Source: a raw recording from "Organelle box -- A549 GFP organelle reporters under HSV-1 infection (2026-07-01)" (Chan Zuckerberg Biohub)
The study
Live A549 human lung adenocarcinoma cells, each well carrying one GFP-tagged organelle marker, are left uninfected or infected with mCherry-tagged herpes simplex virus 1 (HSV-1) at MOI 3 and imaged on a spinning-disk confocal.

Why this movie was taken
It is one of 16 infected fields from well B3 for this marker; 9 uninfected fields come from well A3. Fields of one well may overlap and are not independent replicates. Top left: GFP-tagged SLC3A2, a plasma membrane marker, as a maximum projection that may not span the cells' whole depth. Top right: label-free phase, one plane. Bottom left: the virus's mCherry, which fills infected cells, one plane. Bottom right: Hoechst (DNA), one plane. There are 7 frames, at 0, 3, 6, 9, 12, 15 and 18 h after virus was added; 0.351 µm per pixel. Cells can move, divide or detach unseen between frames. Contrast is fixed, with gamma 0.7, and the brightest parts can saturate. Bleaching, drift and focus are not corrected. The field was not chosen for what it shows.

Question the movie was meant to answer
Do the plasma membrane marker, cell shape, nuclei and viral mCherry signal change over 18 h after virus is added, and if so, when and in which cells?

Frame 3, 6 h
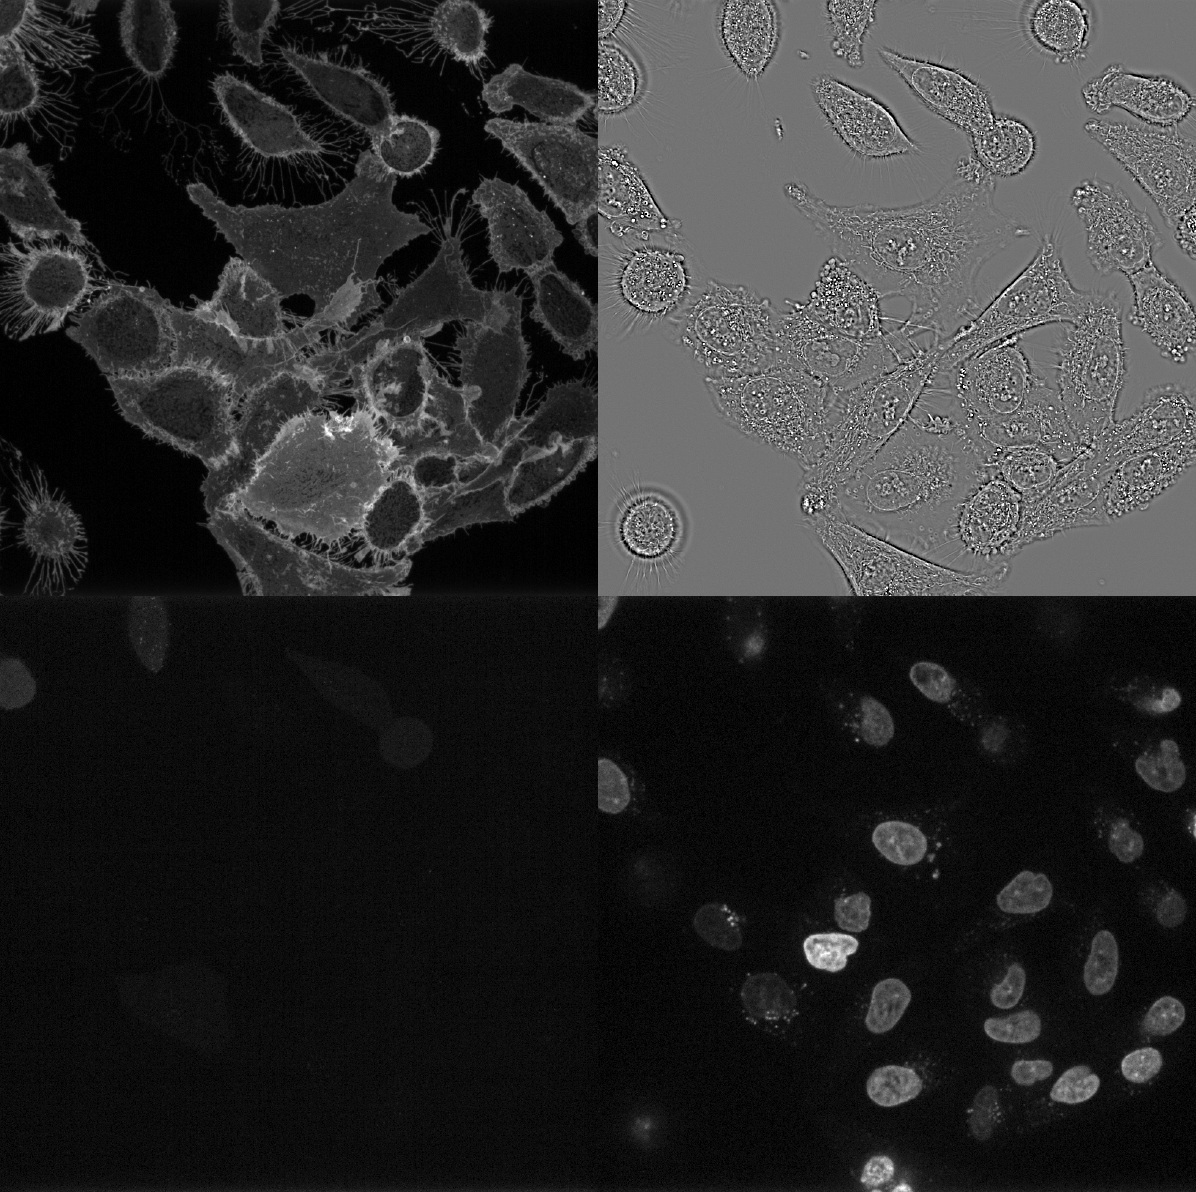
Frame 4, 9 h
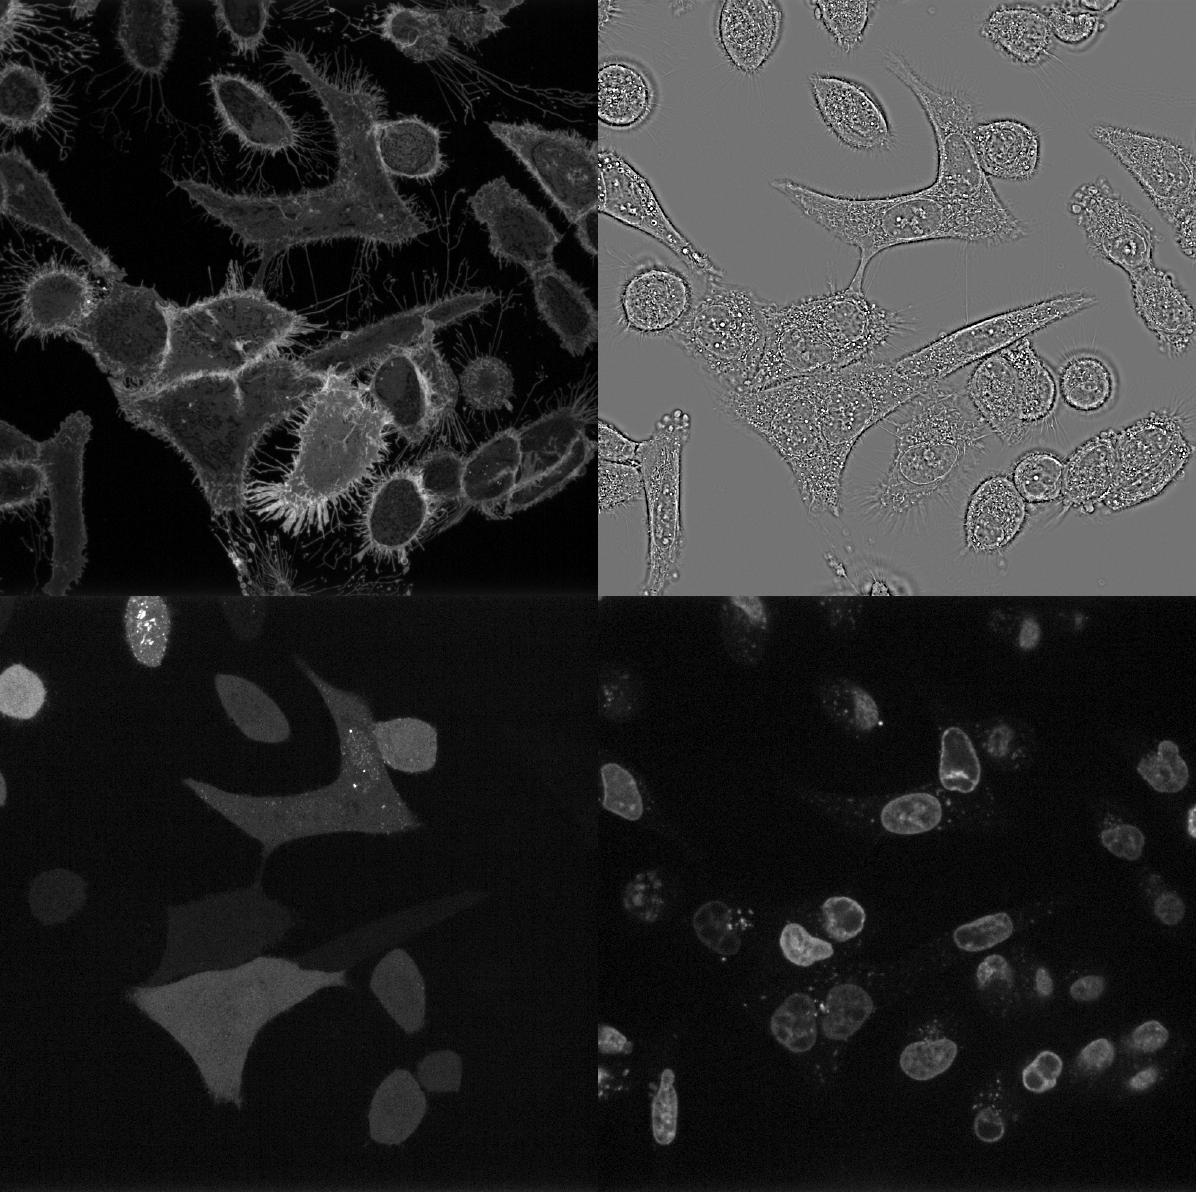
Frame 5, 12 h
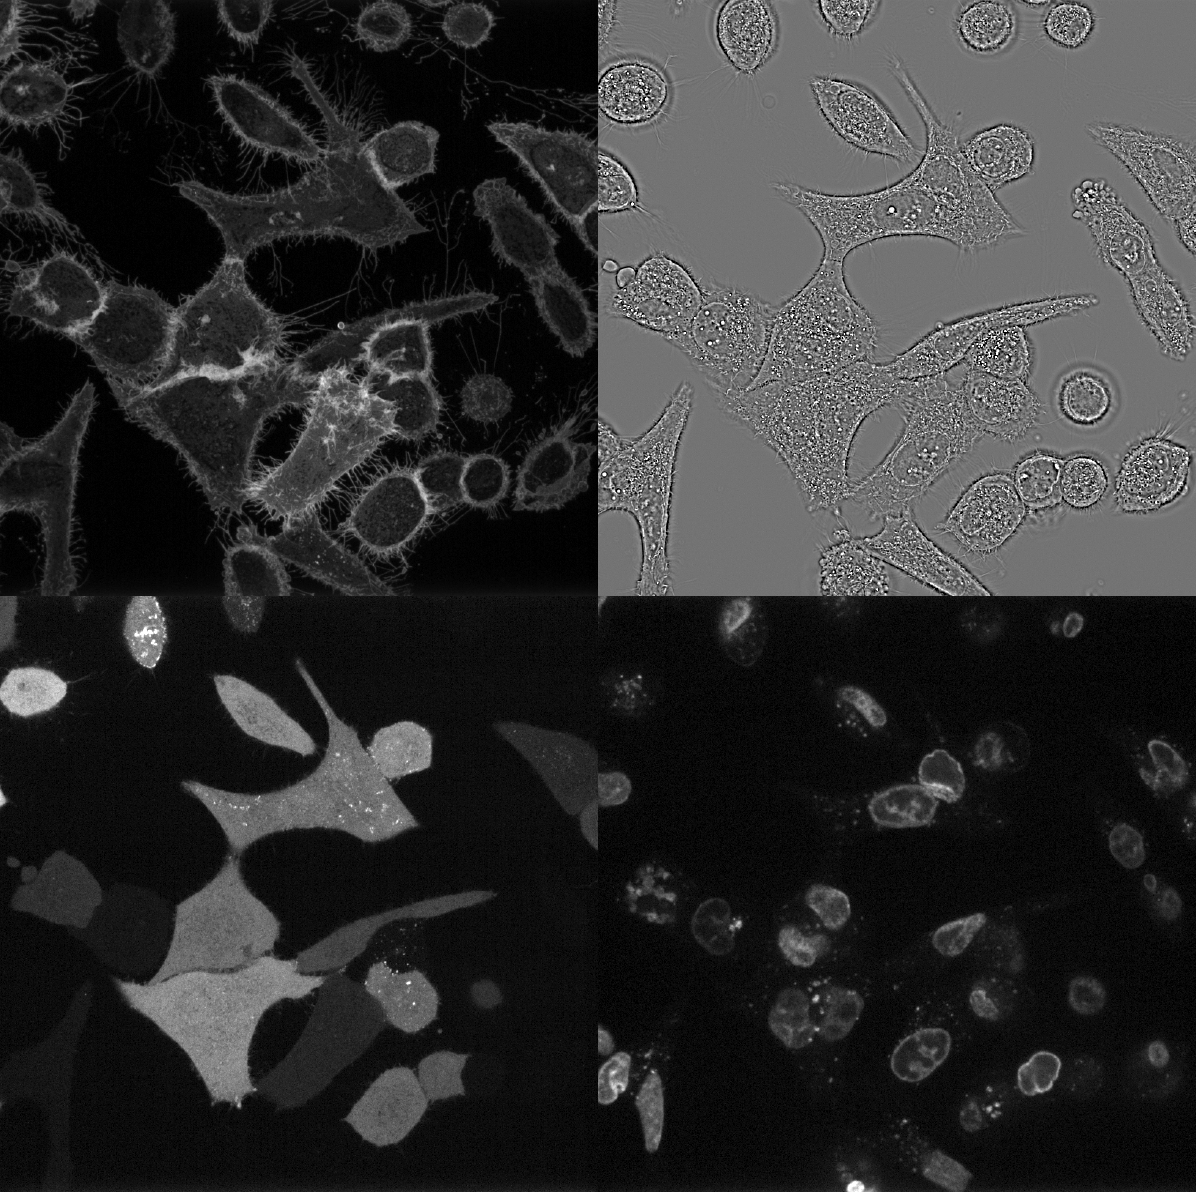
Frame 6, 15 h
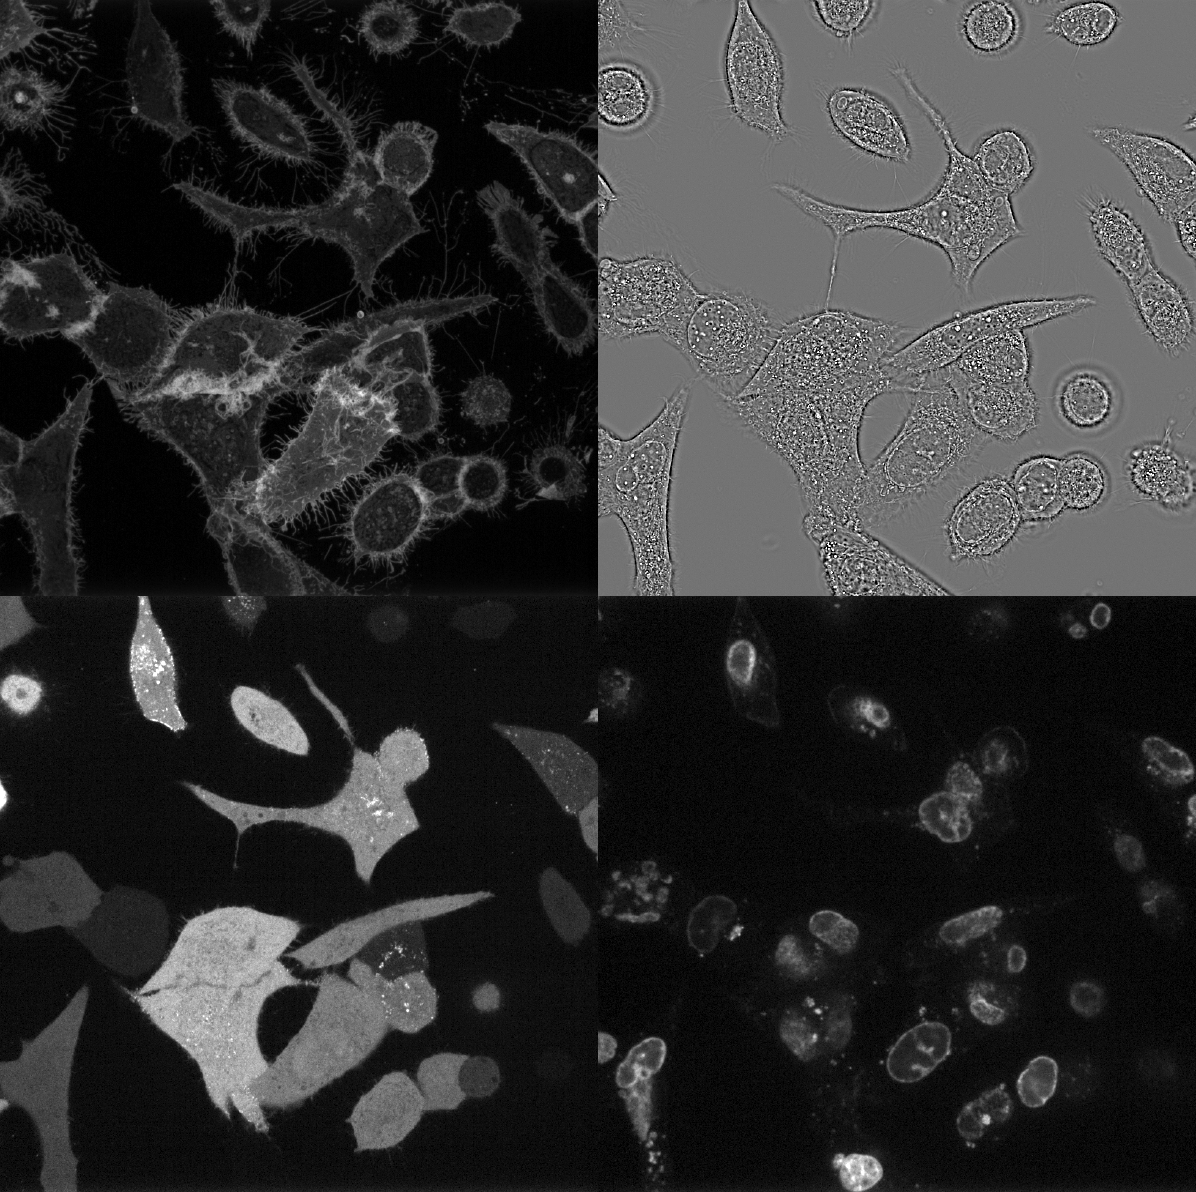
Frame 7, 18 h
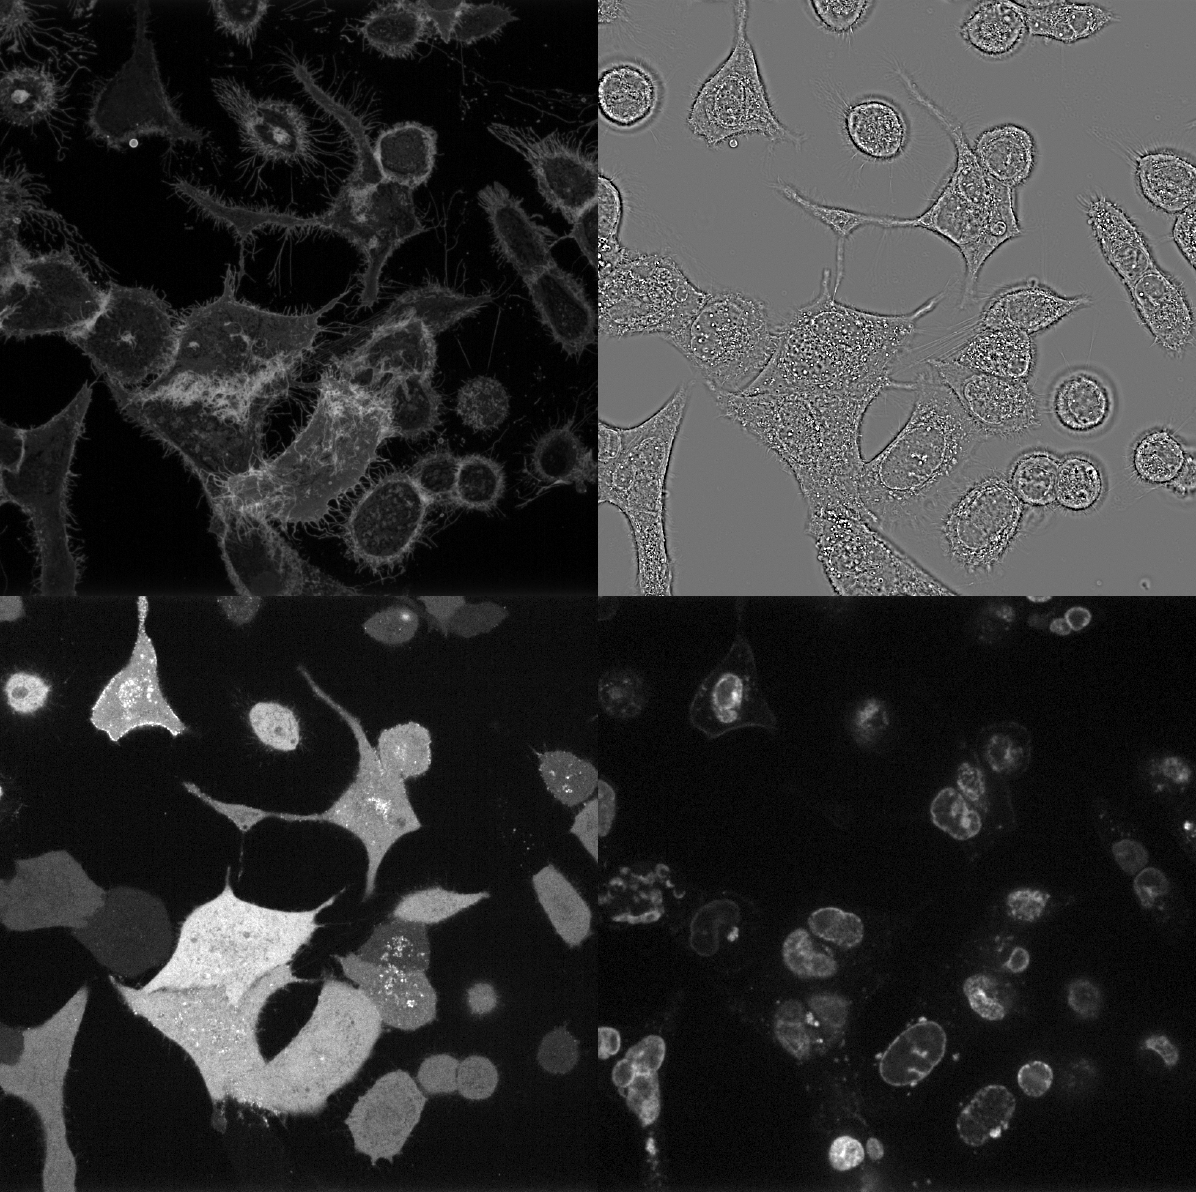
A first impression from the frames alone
Cytoplasmic reporter evens out across a new syncytium while SLC3A2 keeps a territory. Seen: at 15 h the two cells differ in mCherry across a boundary. At 18 h mCherry is continuous and nearly even, yet the former SLC3A2-rich part still carries roughly two to three times more SLC3A2 signal (earlier notes). Established: soluble protein crosses an open fusion pore quickly, whereas a glycoprotein bound to integrins and cortex can diffuse slowly. Inference: HSV-1 syncytia may stay patchworks of donor membrane for some time, so transporters and viral receptors would not be shared at once. More surface folding on one side, or very recent fusion, could also explain it.

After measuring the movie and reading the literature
Fusion unproven: touching infected cells can match
Two touching virus-infected cells reach nearly the same red brightness by 18 h while one keeps more of a green surface protein, but other touching cells in this well match without staying matched, so equal brightness does not prove fusion and a late cell catching up is the likelier, though untested, explanation.

The tests that would settle this, a search for two membranes in the z-stack and imaging through the event, cannot be run here, and the two substitutes I ran, a mCherry step and a seam at the contact, both came out negative for separate cells. I still think separate cells likelier, at about 70%.

What is seen is one pair. At 15 h mCherry drops sharply between an early-infected, SLC3A2-poor cell (L) and a late-infected, SLC3A2-rich cell (R). At 18 h tile medians are 0.603 and 0.563, nearly even, while SLC3A2 is 1.7 to 3 times higher over R depending on placement.

The reader's inference needs fusion, and the evidence for fusion is that brightness matches. Three touching pairs in three of four infected movies show that it can match without lasting sharing. L matches the cell above it at 15 h (0.572 and 0.542) and differs at 18 h (0.603 and 0.789). In other3 a pair is level at 12 h, with no seam on one of two lines, and then stands at 0.20 against 0.62. In other4 a late cell overtakes its neighbour. I chose these three after looking, so they show possibility, not frequency. The automated count points the other way: near pairs equal at 15 h diverge in 4 of 18 cases against 48 of 96 distant ones; many near pairs look like nuclei in one cell, a judgement made by eye afterwards.

R could rise unaided. It gained 0.30 from 12 to 15 h, when a sharp step was still present, and 0.20 afterwards, as 7 of 40 comparable tracks did. L did not fall. Reporter onset in HSV-1 infection is known to vary by more than 3 h between cells (PMC5671993). mCherry puncta stay different. The SLC3A2 front bears filopodia over L and is 0.31 to 4.5 um wide.

Against me are the missing step and seam, an SLC3A2 box ratio falling from 3.7 to 1.7, and phase texture growing alike. A recent or partial fusion would fit these, and I give any fusion about 30%, with lasting SLC3A2 territory at 8%.

The data format could itself make the picture: GFP is a maximum projection, so R's membrane lying over L looks like a patch on one cell, and mCherry is one plane, so a slanted contact between equally bright cells can lack a seam. Cause and mechanism are untested, and nothing here speaks to HSV-1 syncytia in general. As new there is only the caution that equal reporter brightness does not prove fusion.

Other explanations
1. Fusion, SLC3A2 slow to mix (the reader's reading): about 8%. For: no step or seam at 18 h, SLC3A2 still 1.7-3 times higher. Against: no independent sign of fusion; 3 contacts show that equality alone is not proof; a sharp front with filopodia would need very little SLC3A2 movement (inference, no mobility measured).
2. Recent fusion, or fusion with partial SLC3A2 mixing: about 17%. For: missing seam, SLC3A2 box ratio falling 3.7 to 1.7, phase texture converging. Against: R had other means of rising; puncta not shared. Frames 3 h apart cannot exclude it.
3. Fusion with mixed membrane, difference due only to folding: about 4%. Against: the dim parts of R are also brighter (10th percentile ratio 2.0) and R was brighter from 9 h.
4. Saturation or display: under 1%.

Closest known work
Nearest opened: PMC5671993 (passages), HSV-1 reporter time-lapse, onset varies between cells by more than 3 h. Same: asynchronous rise, enough for a late cell to catch up. Differs: nuclear mCherry, no contacts or membrane marker.
PMC5962101 (passages): says cell fusion rarely occurs in HSV-1 infections; syncytia follow certain mutations or salubrinal. Differs: fixed ZO-1 staining, no membrane protein mixing.
PMC10901367 (abstract only): heterogeneous single-cell HSV-1 kinetics. PMC8472851 (abstract only): review of HSV-1 fusion glycoproteins.
Searches on membrane mixing after fusion and CD98 diffusion returned no paper on CD98 in HSV-1 syncytia. Left as new: nothing shown; only a caution that equal reporter brightness at a contact is not proof of fusion.

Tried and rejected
- My first draft's residual mCherry step at the front: not reproduced by five local lines, withdrawn. Its claim that cells 'often' match and part: withdrawn, the count is 3 chosen contacts. Its front width of about 1 um: now a range of 0.31-4.5 um.
- Automated pairs: 3 of 10 near pairs v 52 of 273 far pairs equalise (Fisher p 0.41), uninformative; near pairs mix same-cell nuclei and neighbours, and the L-R pair was not scored.
- Some boxes in a check fell on background or on a cell instead of background; not used. U-L sigmoid at 15 h did not converge on the contact. Phase correlation for 12-15 h failed.
- Control neighbour SLC3A2 ratio above 2: 1 of 9, 0 of 9, 1 of 9 pairs at 0, 9, 18 h, too few to compare.
- Mass balance not attempted: single plane, unknown thickness.

